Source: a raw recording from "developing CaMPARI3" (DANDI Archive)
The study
CaMPARI is a fluorescent calcium sensor that violet light converts permanently from green to red while calcium is high. It also dims reversibly when it binds calcium. To develop CaMPARI3, CaMPARI1 and candidate variants were expressed in mice with viral vectors and compared by two-photon imaging of the living visual cortex.

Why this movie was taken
It is one of many recordings made to compare variants. It shows CaMPARI1 variant 11, delivered by retro-orbital PHP.N-capsid virus, in mouse phpV11-4 (P60), about 80 µm deep by the recording's name, with 950 nm excitation. It was recorded during visual stimulation; type and timing are not stored. Left: fluorescence, darker when calcium rises. Right: the same area, with the fall below each pixel's 85th percentile in this clip, in noise units, shown brighter. The clip runs 0 to 59.6 s, 150 frames 0.4 s apart, each averaging 12 raw frames, smoothed in time and space (more on the right). It is a crop and an excerpt of a longer recording, placed using the authors' traces, so not a random sample. Motion and bleaching are uncorrected; faint flickering mottle is noise, and tissue movement, bleaching, stray light or vessel shadows can also show. Scale not recorded.

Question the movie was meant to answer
Does this variant's fluorescence change during the recording, and if so where, when, and is it local or field-wide?

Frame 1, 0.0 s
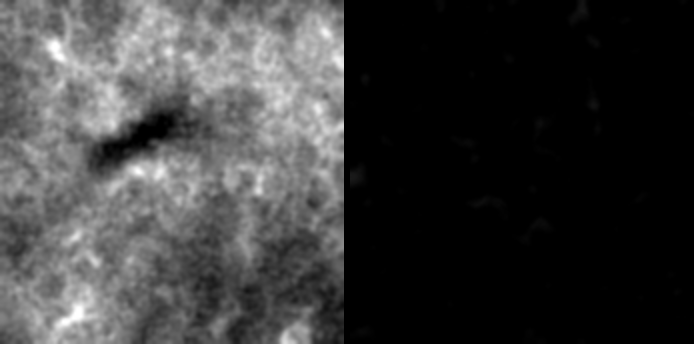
Cortical neurons here carry CaMPARI1 variant 11, delivered through the bloodstream by a capsid that crosses into the brain. At about 80 µm deep in mouse visual cortex, we are probably in layer 1, where few cell bodies sit among dense apical dendrite tufts and incoming axons. That fits the mottled, nearly continuous fluorescence, with a few brighter patches that may be thicker processes or small cell bodies. The sharply dark, elongated gap is probably a blood vessel, whose lumen contains no sensor; the broader dim region below could be a shadow from a vessel above or weaker expression.

When neurons fire or receive strong synaptic input, calcium enters through voltage-gated channels and NMDA receptors. In CaMPARI, calcium-bound calmodulin grips its partner peptide and reversibly dims the green chromophore, so activity should appear as darkening, separate from permanent violet-driven conversion. The recording tests whether visual stimulation produces such dimming, and whether it is confined to single processes or shared across the neuropil.

At this moment the tissue is close to its bright, presumably low-calcium reference: the fall map is almost empty, with only faint scattered specks compatible with noise. Absolute calcium, and whether a stimulus is on, cannot be read from this frame.

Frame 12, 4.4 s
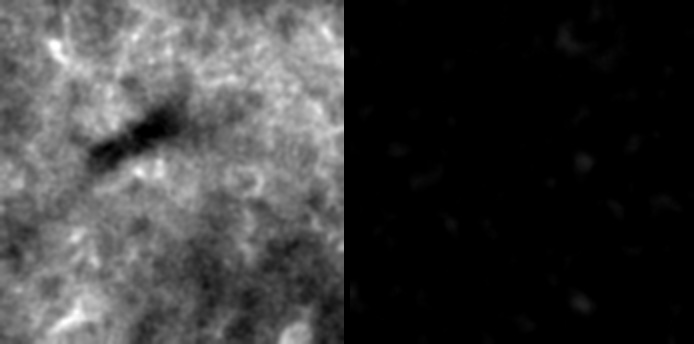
The neuropil stays near its bright, presumably low-calcium reference for about 3.6 s, with the fall map practically empty. Whatever spiking and synaptic input the dendrites and axons receive in that time is therefore not raising calcium enough, in enough sensor at once, for this variant to dim detectably.

Fluorescence across the whole tissue then begins to fall, by about 2.5% between 3.6 and 4.4 s. The fall map shows this only as a few faint, separated patches, because it counts only losses below a reference that the tissue was exceeding. A small calcium rise shared by many dendrites and axons would do this; a change in excitation light would look much the same, so the next frames must show whether it grows, holds or reverses.

Below the vessel, a ring of sensor around a darker centre holds its shape throughout. It is probably a small cell body with sensor in its cytoplasm and little in its nucleus, and it shows no dimming beyond that of its surroundings.

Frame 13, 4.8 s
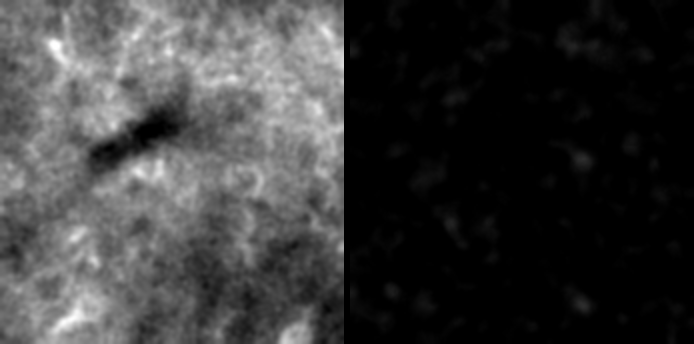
A small, shared dimming of the neuropil has deepened: fluorescence across the field is now about 3.5% lower than at 3.6 s, and it has fallen on all sides of the vessel. The faint patches in the fall map are the places where this general loss happens to cross the map's threshold, so they should not be read as separate active processes. Weak calcium entry shared by many dendrites and axons is a possible cause, perhaps through common synaptic input. In other work, neuropil signals in mouse visual cortex are highly coherent over at least 200 µm [PMC5519560].

The clearest patch sits at the upper edge of the ring-shaped probable cell body, but the ring as a whole does not dim relative to its surroundings, so that cell shows no transient of its own. The vessel lumen, which lacks sensor, loses much less light.

Tissue structures stay in place, so movement is an unlikely cause. A field-wide loss of excitation light would look similar, however.

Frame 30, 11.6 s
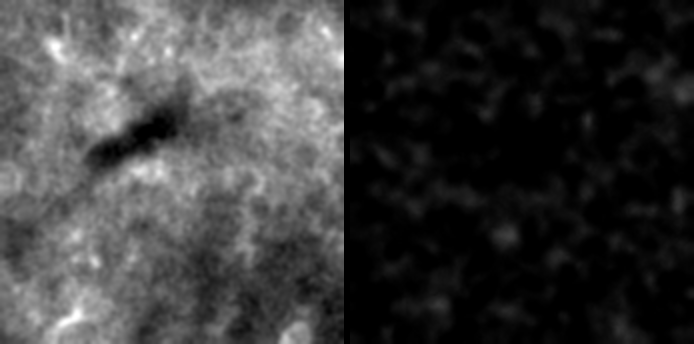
Calcium probably begins to rise across much of the neuropil shortly before 11.2 s. Fluorescence falls by about 3% between 10.8 and 11.6 s, on all sides of the vessel together, as expected if many dendrites and axons are recruited by shared input, perhaps visual. The structures stay in place, including the ring-shaped probable cell body, so a shift of the tissue is an unlikely cause; a drop in excitation light remains possible.

The dimming at 4.8 s was a separate, smaller episode. It reached its low point at 4.8 to 5.2 s, and the tissue brightened again by 8.8 s and held steady until 10.8 s. Its reversal shows that it was neither bleaching nor permanent conversion.

One small patch beside the bright process below the vessel dims from 9.2 s, is strongest at about 10.0 s, roughly 6% below its surroundings, and is already recovering by 11.6 s, while the wider dimming grows. It could be local calcium entry in a process, though slight movement of a bright punctum could mimic so small a change.

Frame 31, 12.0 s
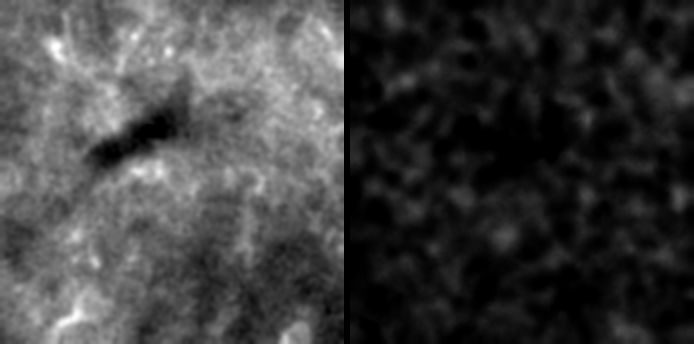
Calcium is probably still rising across the neuropil. Fluorescence falls further within 0.4 s, to nearly 5% below its level at 10.8 s, and weak dimming now fills in between the earlier patches on all sides of the vessel. The loss is shared by bright and dim tissue, which fits either a calcium rise in many fine processes at once or a general loss of light.

Near-simultaneous recruitment would fit common input, such as visual drive or an arousal-related signal, opening NMDA receptors and voltage-gated channels in many dendrites and axons. The unevenness of the map is mostly noise, and smoothing in time makes patches appear to persist, so single patches cannot be assigned to active processes.

The thin processes above the vessel, the vessel outline and the ring-shaped probable cell body keep their form and place, so there is no sign of a tissue shift. Recovery to the earlier brightness would favour calcium over bleaching.

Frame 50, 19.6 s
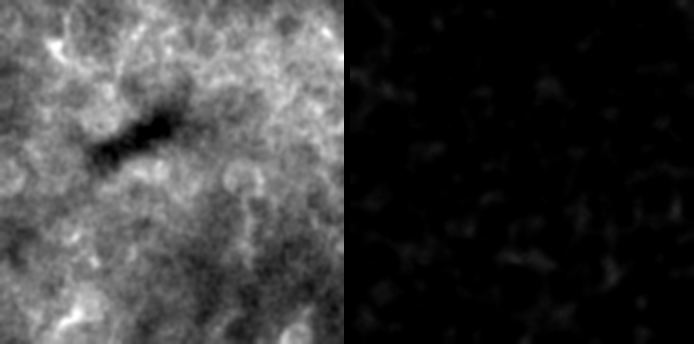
Calcium in the neuropil probably falls back toward its low reference during this interval, but the recovery is slow and incomplete. The shared dimming is deepest at 12.4 s, about 5% below the level before it. Fluorescence regains roughly a third of the loss by 15.2 s and about 70% by 19.2 s, when only sparse specks remain in the fall map, before slipping slightly at 19.6 s. If this is calcium, shared input eased while pumps and exchangers cleared the ion and the sensor released it. CaMPARI1 itself releases calcium slowly in other work [PMC6202339], so the sensor may stretch the tail. The part not regained could be slow bleaching.

The individual patches change position between 12.0, 13.2 and 14.4 s, so the shared, field-wide level is the credible signal, not activity in particular processes.

The ring-shaped probable cell body, the small puncta above the vessel and the vessel itself hold their place and form through the fall and recovery. A focus shift is therefore a weak explanation, although a change in excitation light is not excluded.

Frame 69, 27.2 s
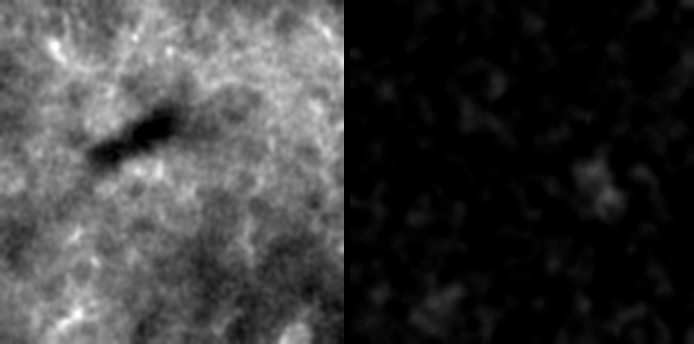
The ring-shaped probable cell body below the vessel now probably has a calcium transient of its own, the strongest local response so far. It is quiet at 23.6 s, starts to dim by 24.4 s, is about 20% darker than its surroundings at 25.2 to 25.6 s, and has only a weak trace by 27.2 s. The whole soma-sized area darkens, so in the raw fluorescence the ring turns into a dark disc.

A burst of spikes, opening voltage-gated channels, would load the soma this way; calcium clearance and release from the sensor would then let it brighten. The field as a whole falls by little more than 1% at the same time and nothing moves, so neither a loss of light nor a focus shift can explain it. Whether a stimulus drove it is unknown.

Earlier, the neuropil dims together again, by about 3% between 19.2 and 20.4 s. Within this, a compact structure beside the vessel's upper end dims a further 7% at 20.4 to 20.8 s and fades by about 22 s. That is probably a local calcium rise in a process or the edge of a small soma, because it stands well above the shared change.

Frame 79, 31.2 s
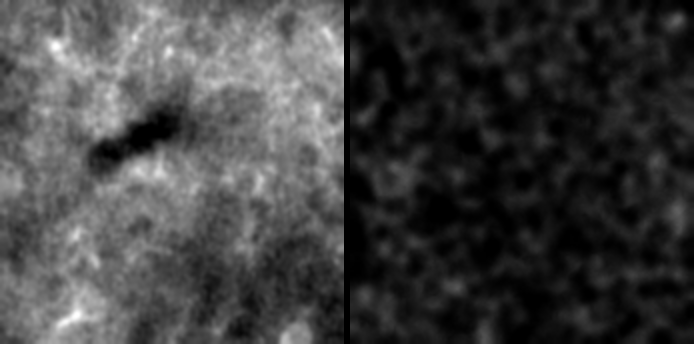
The neuropil probably enters another shared calcium rise, after the ring-shaped cell body has finished its own transient. That cell is back to the brightness of its surroundings by 28.0 s, which supports reversible calcium release from the sensor as pumps and exchangers cleared the ion. A weak spot of dimming at 27.6 to 28.0 s lies just outside its lower rim and outlasts it, so it is probably not the cell body's remnant; it could be a neighbouring process, but it is too weak to call.

Fluorescence then declines gradually across the tissue, by about 2.5% from 27.2 to 31.2 s, with a brief pause near 30.4 s. The fine pattern reshuffles, so only the shared level is credible. Common input to many dendrites and axons, perhaps visual or arousal-related, could produce it, as could a small change in excitation light.

The ring keeps its rim at 31.2 s and the vessel and bright lower process keep their form, so there is no second transient of that cell here and no sign of a tissue shift.

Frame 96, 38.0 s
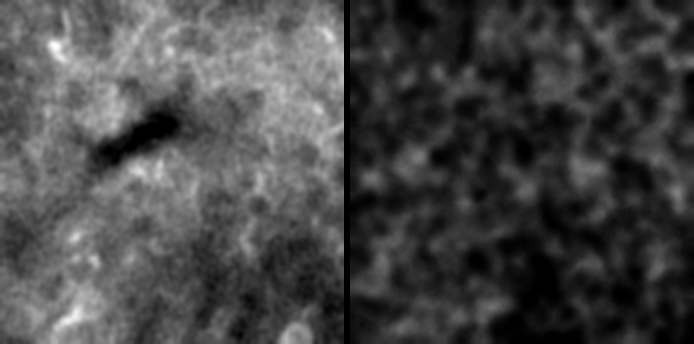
The ring-shaped probable cell body below the vessel probably has a second calcium transient, riding on another shared dimming of the neuropil. The tissue brightens from 31.6 to 32.8 s and holds until 35.6 s, with the ring distinct. The field-wide fall then starts at 36.0 s, and the cell pulls away from it at 36.4 s, reaching about 8% below its surroundings at 36.8 s. This is less than half the size of the event at 25.2 s, but its recurrence over the same soma supports the cell's own spiking, with calcium entering through voltage-gated channels. The cell is still about 5% below its surroundings at 38.0 s, so its calcium has not yet cleared.

The shared dimming deepens until 38.0 s, about 3.5% below the level at 35.6 s. The fall map looks fuller than in earlier episodes mainly because the tissue has also been losing brightness slowly since the start; the drop itself is smaller than the one at 12.4 s. Shared input could be loading many dendrites and axons. The vessel's width and the form of the bright lower process are unchanged, so there is no sign of a focus shift.

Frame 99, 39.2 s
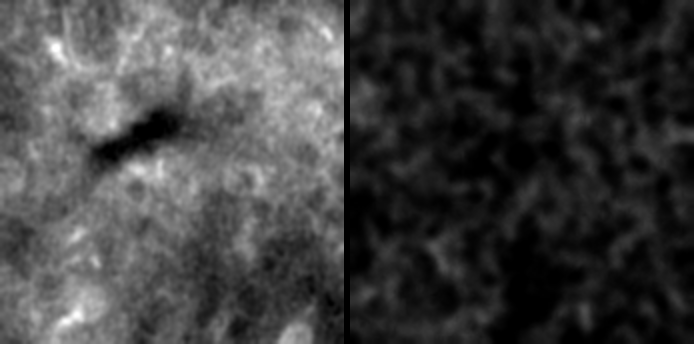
The shared dimming of the neuropil eases between 38.0 and 39.2 s, but only in part: fluorescence regains a little under half of what it lost after 35.6 s and then levels off. If it was calcium, common input to the dendrites and axons has weakened, and clearance with release from the sensor is letting the tissue brighten. The recovered part cannot be bleaching or permanent conversion; the part that stays down could be slow bleaching or continued activity.

The ring-shaped cell body recovers over the same second, from about 5% below its surroundings at 38.0 s to about 1% at 39.2 s, and its rim becomes distinct again. Its second transient therefore lasted about 3 s, much like the first, although it was weaker.

The vessel, the thin processes above it and the cell body at the lower edge stay in place and keep their form, so movement of the imaged plane is not a good explanation for the fall or the recovery. A compact spot below the vessel stays dim until 38.8 s and is gone by 39.2 s, too weak to call a local transient.

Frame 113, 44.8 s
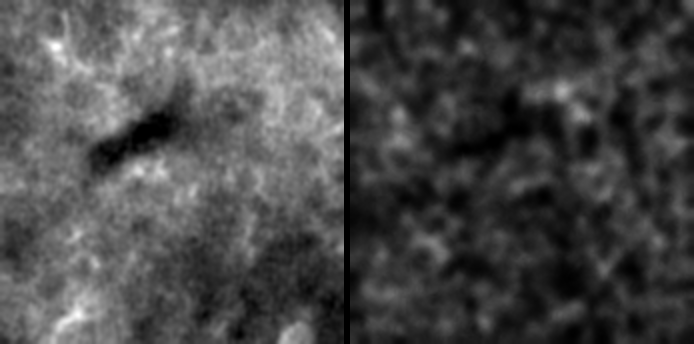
The neuropil does not return to its bright reference in this interval. From 39.6 to 44.0 s fluorescence stays about 5 to 6% below its level at the start, with two small further dips near 41.4 and 42.8 s, and weak dimming is present everywhere in the fall map. This lasting deficit could be slow bleaching or drift, with small shared calcium changes on top. The ring-shaped probable cell body stays visible and shows no transient of its own.

A clearer shared fall begins after 44.0 s and reaches about 2% by 44.8 s. If it is calcium, common input is again opening NMDA receptors and voltage-gated channels in many dendrites and axons. Dimming over the ring is slight and not separable from the rest.

The strongest dimming lies beside the vessel's upper end, at the same site that dimmed at 20.4 s. Its return makes a local calcium rise in one process or small soma more likely, and the neighbouring structures do not move.

The steeper shared falls began near 4, 11, 20, 36 and 44 s, roughly 8 s or a multiple of it apart. A repeated visual input could pace them, but arousal or light fluctuations cannot be excluded without stimulus timing.

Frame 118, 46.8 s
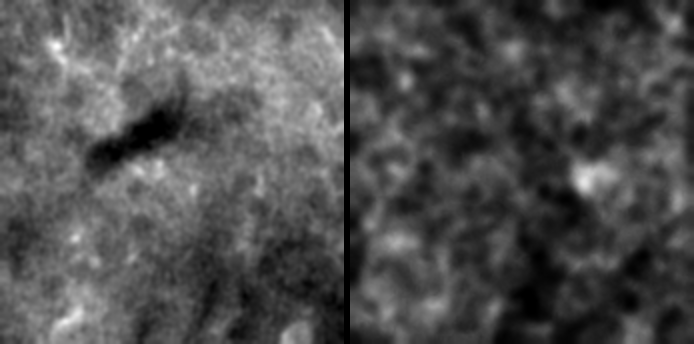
The compact structure beside the vessel's upper end probably has its second brief calcium transient. Dimming that began there at 44.8 s is strongest at 45.2 to 45.6 s, about 6% below its surroundings, and is mostly gone by 46.8 s. Calcium entering a dendrite segment or the edge of a small soma and then being cleared would fit this fixed place and roughly 2 s course. It is the site that dimmed at 20.4 to 20.8 s, and the neighbouring tissue stays put, so movement is a weak explanation.

At 46.8 s the ring-shaped cell body to the right of and below the vessel dims abruptly, from about 4% below its surroundings at 46.4 s to about 9%. This is the same soma that dimmed at 25.2 and 36.8 s, so it is probably a third calcium transient of that cell, with its rim again fading from view. It needs to persist to count as an event.

The neuropil stays dim as a whole. Its shared level partly recovers at 46.0 s and falls again by 46.8 s, so this episode probably has two phases, perhaps two bouts of common input to the dendrites and axons.

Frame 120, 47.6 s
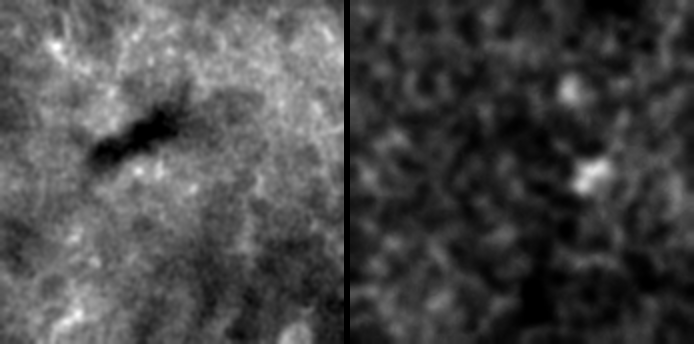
The ring-shaped cell body to the right of and below the vessel now probably has a clear third calcium transient, meeting the persistence test set at 46.8 s. Its dimming covers the same soma-sized area as before, is deepest at 47.2 s, about 11% below its surroundings, and is still about 10% at 47.6 s, while the shared dimming of the surrounding neuropil fades. A field-wide loss of brightness would not leave this cell behind. Spikes opening voltage-gated channels could load it this way. Its rim is hard to see now because calcium-bound sensor in the cytoplasm is dim. The event is about half the size of the one at 25.2 s and somewhat stronger than the one at 36.8 s.

The structure beside the vessel's upper end, which had largely recovered by 46.8 s, dims again to about 5% below its surroundings by 47.6 s. It may be a process of the same cell or of another sharing its input, but it also dims when this cell is quiet, so the two are not simply one unit.

The vessel and bright lower process keep their form and place, so movement is unlikely.

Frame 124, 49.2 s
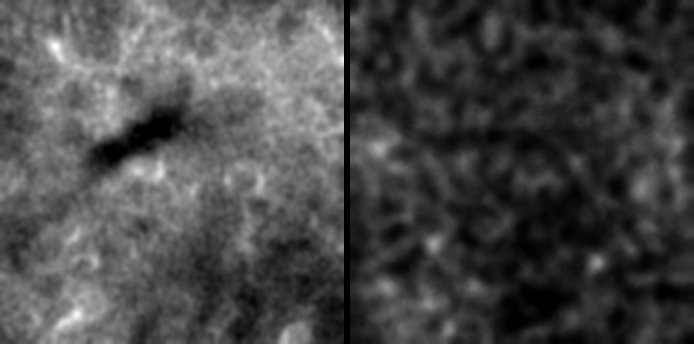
The ring-shaped cell body to the right of and below the vessel ends its third local transient. It is about 7% below its surroundings at 48.0 s, 4% at 48.4 s and level with them by 49.2 s. As it brightens, its ring of sensor around a darker centre emerges again, clearly by 48.8 to 49.2 s. Pumps and exchangers would lower its calcium, letting the sensor release the ion and the cytoplasmic rim stand out, just as after its transients at 25.2 and 36.8 s.

The structure beside the vessel's upper end fades on nearly the same schedule, from about 4% below its surroundings at 48.0 s to none by 48.8 s. Shared input or a common cell remains possible, but no connection is visible.

The neuropil as a whole changes little here and stays below its brightness at the start, so the recovery belongs to these two places and not to a field-wide brightening. Tissue structures keep their place, so the rim's return needs no shift of the imaged plane. Weak patches toward both sides of the tissue are too faint to call transients.

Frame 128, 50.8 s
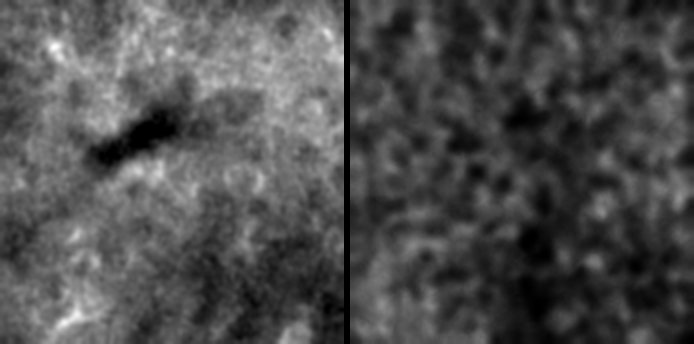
The neuropil enters another weak, shared dimming, building gradually over about 1.6 s rather than switching on in one place. Fluorescence falls by only about 1% between 49.2 and 50.8 s, on all sides of the vessel. If it is calcium, common input is again opening NMDA receptors and voltage-gated channels in many dendrites and axons, but only slightly. The tissue was already well below its brightness at the start, so the full look of the fall map at 50.8 s comes mostly from that slow loss and less from this small step.

The bright process near the lower edge, the vessel and the small rings hold their place and form, so a recurring shift of the imaged plane is not supported. A slight change in excitation light remains possible for a change this small and even.

No cell body shows separable, soma-sized dimming, and the ring-shaped cell right of and below the vessel stays level with its surroundings after its recent transient. Two compact spots present at 49.2 s weaken into the rising background, so I would not call them transients.

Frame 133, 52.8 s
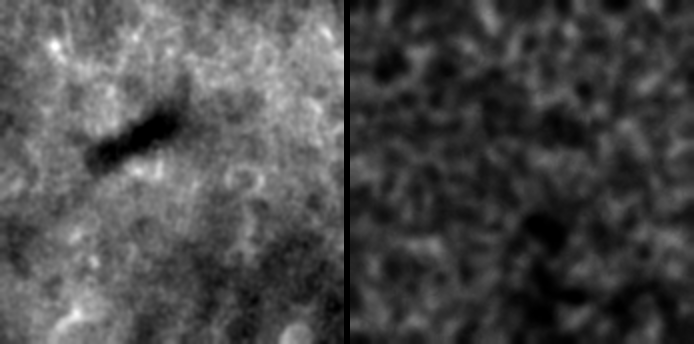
The neuropil hardly recovers in this interval. The shared dimming stays close to its 50.8 s level until 52.4 s, with a slight dip again near 52.0 s, and eases by less than 1% by 52.8 s while the fall map becomes a faint, reshuffling mesh. If this is calcium, common input to the dendrites and axons is continuing at a low level, or the sensor is releasing calcium slowly. A plateau this weak could also be slow loss of fluorescence, which does not reverse; continued brightening would be needed to favour calcium.

The vessel, the grey area beside its upper end and the bright process near the lower edge keep their place and form, so drift of the imaged plane is not evident.

The ring-shaped cell body to the right of and below the vessel stays visible throughout, without soma-sized dimming, so it shows no new transient. A small spot just below it at 50.8 s fades into the background by 52.0 s and is too weak to count as local calcium entry.

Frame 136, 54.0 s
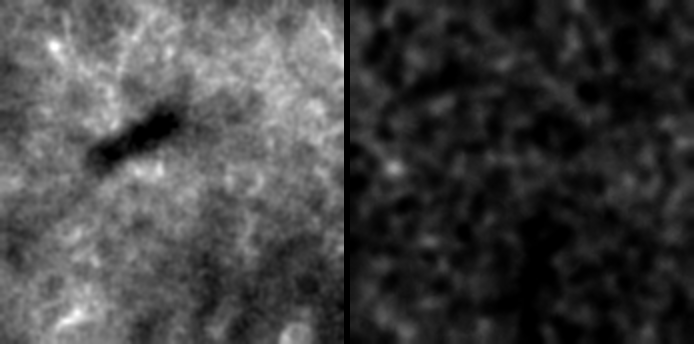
The neuropil is brightening, but it does not reach its original reference. Fluorescence rises by about 1.7% between 52.8 and 54.0 s on all sides of the vessel and is still climbing, while the mesh of dimming thins. It remains about 6% below its level at the start of the recording. If the reversible part is calcium, pumps and exchangers are clearing what common input let in, and the sensor is releasing it; the lasting deficit is more likely slow bleaching or drift. The shared episode that began near 50 s has therefore lasted about 4 s so far.

The ring-shaped cell body to the right of and below the vessel keeps its rim, without soma-sized dimming, which is consistent with low calcium there. The surrounding structures hold their place, so the brightening is not explained by a shift of the imaged plane.

Near the vessel's lower end, a small spot dims at 53.6 s and persists at 54.0 s; another further below fades. Either could be calcium in a fine process, but both are too weak to call transients.

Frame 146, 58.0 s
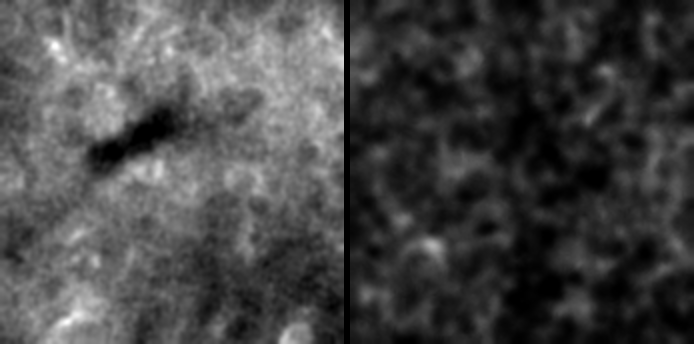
The neuropil is at its brightest of this stretch at 54.8 to 55.2 s, still about 5% below the start, and then probably enters another weak shared dimming. Fluorescence falls by about 2% between 55.2 and 56.4 s on all sides of the vessel and stays near that level to 58.0 s. If it is calcium, common input is again slightly loading many dendrites and axons, but the fine mesh reshuffles, so individual patches cannot be assigned to processes. The small spot near the vessel's lower end spreads and fades by 55.2 s, so it was not a transient.

A curved streak of dimming above the bright lower process is clear at 56.8 to 57.2 s and shrinks to a compact patch by 58.0 s. Calcium in a thin process could do this, but it is only 2 to 3% below its surroundings, within the range of slow local fluctuations, so I would not call it a transient. The vessel and the lower process show no displacement.

The ring-shaped cell body right of and below the vessel stays visible, without soma-sized dimming, so its calcium is probably low.

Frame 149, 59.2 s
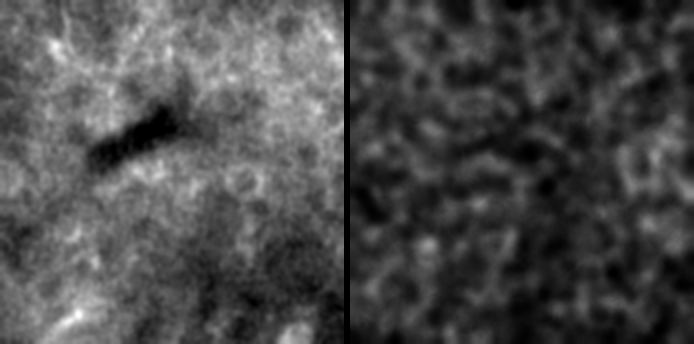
The neuropil stays in its weak shared dimming, which deepens by about 1% more to 59.2 s and has not recovered. If it is calcium, common input is still slightly loading many dendrites and axons, but the mesh keeps reshuffling, so only the shared level is credible. Slow bleaching could account for part of the remaining deficit.

The patch above the bright lower process stays compact to 58.8 s and weakens by 59.2 s. It is only a few percent below its surroundings, so it remains too weak to assign to a process. The streaks beside and below the vessel and the loose ring of dimming farther from it are likewise at the level of the mesh, and the last frames are grainier, so I would not read activity or movement into them.

The ring-shaped cell body right of and below the vessel keeps its rim without dimming, so it shows no new transient.

The best evidence for local calcium remains the repeated soma-sized dimming of that cell, at 25.2, 36.8 and 47.2 s; the field-wide episodes remain ambiguous.

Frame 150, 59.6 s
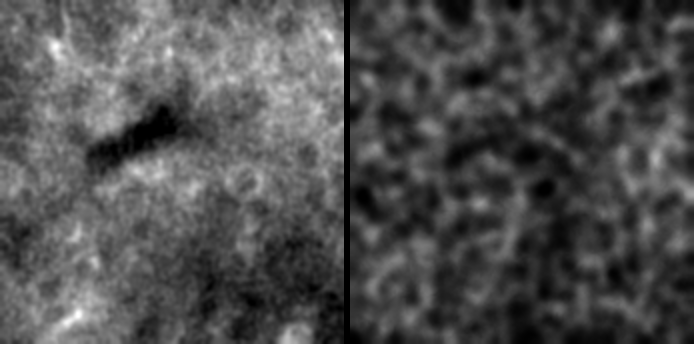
The neuropil is still in its weak shared dimming as the clip ends, and it dims by nearly another 1% over this last 0.4 s rather than recovering. This episode began at about 55.6 s and has lasted about 4 s. If it is calcium, common input to the dendrites and axons is still present; because its reversal is not seen, bleaching or a change in excitation light cannot be ruled out here as bleaching could for the parts of earlier episodes that recovered. The final frame is also the noisiest, so this last step deserves little weight.

No cell shows a local calcium transient. The compact patch above the bright lower process flattens into the background, and the loose ring of dimming I noted at 59.2 s breaks up, so it was probably noise. A faint streak of dimming below the vessel's upper end looks longer; it could be calcium in a thin dendrite, but it is no stronger than the surrounding mesh and no matching process is visible in the fluorescence. The ring-shaped cell body nearby keeps its rim, consistent with low calcium there.

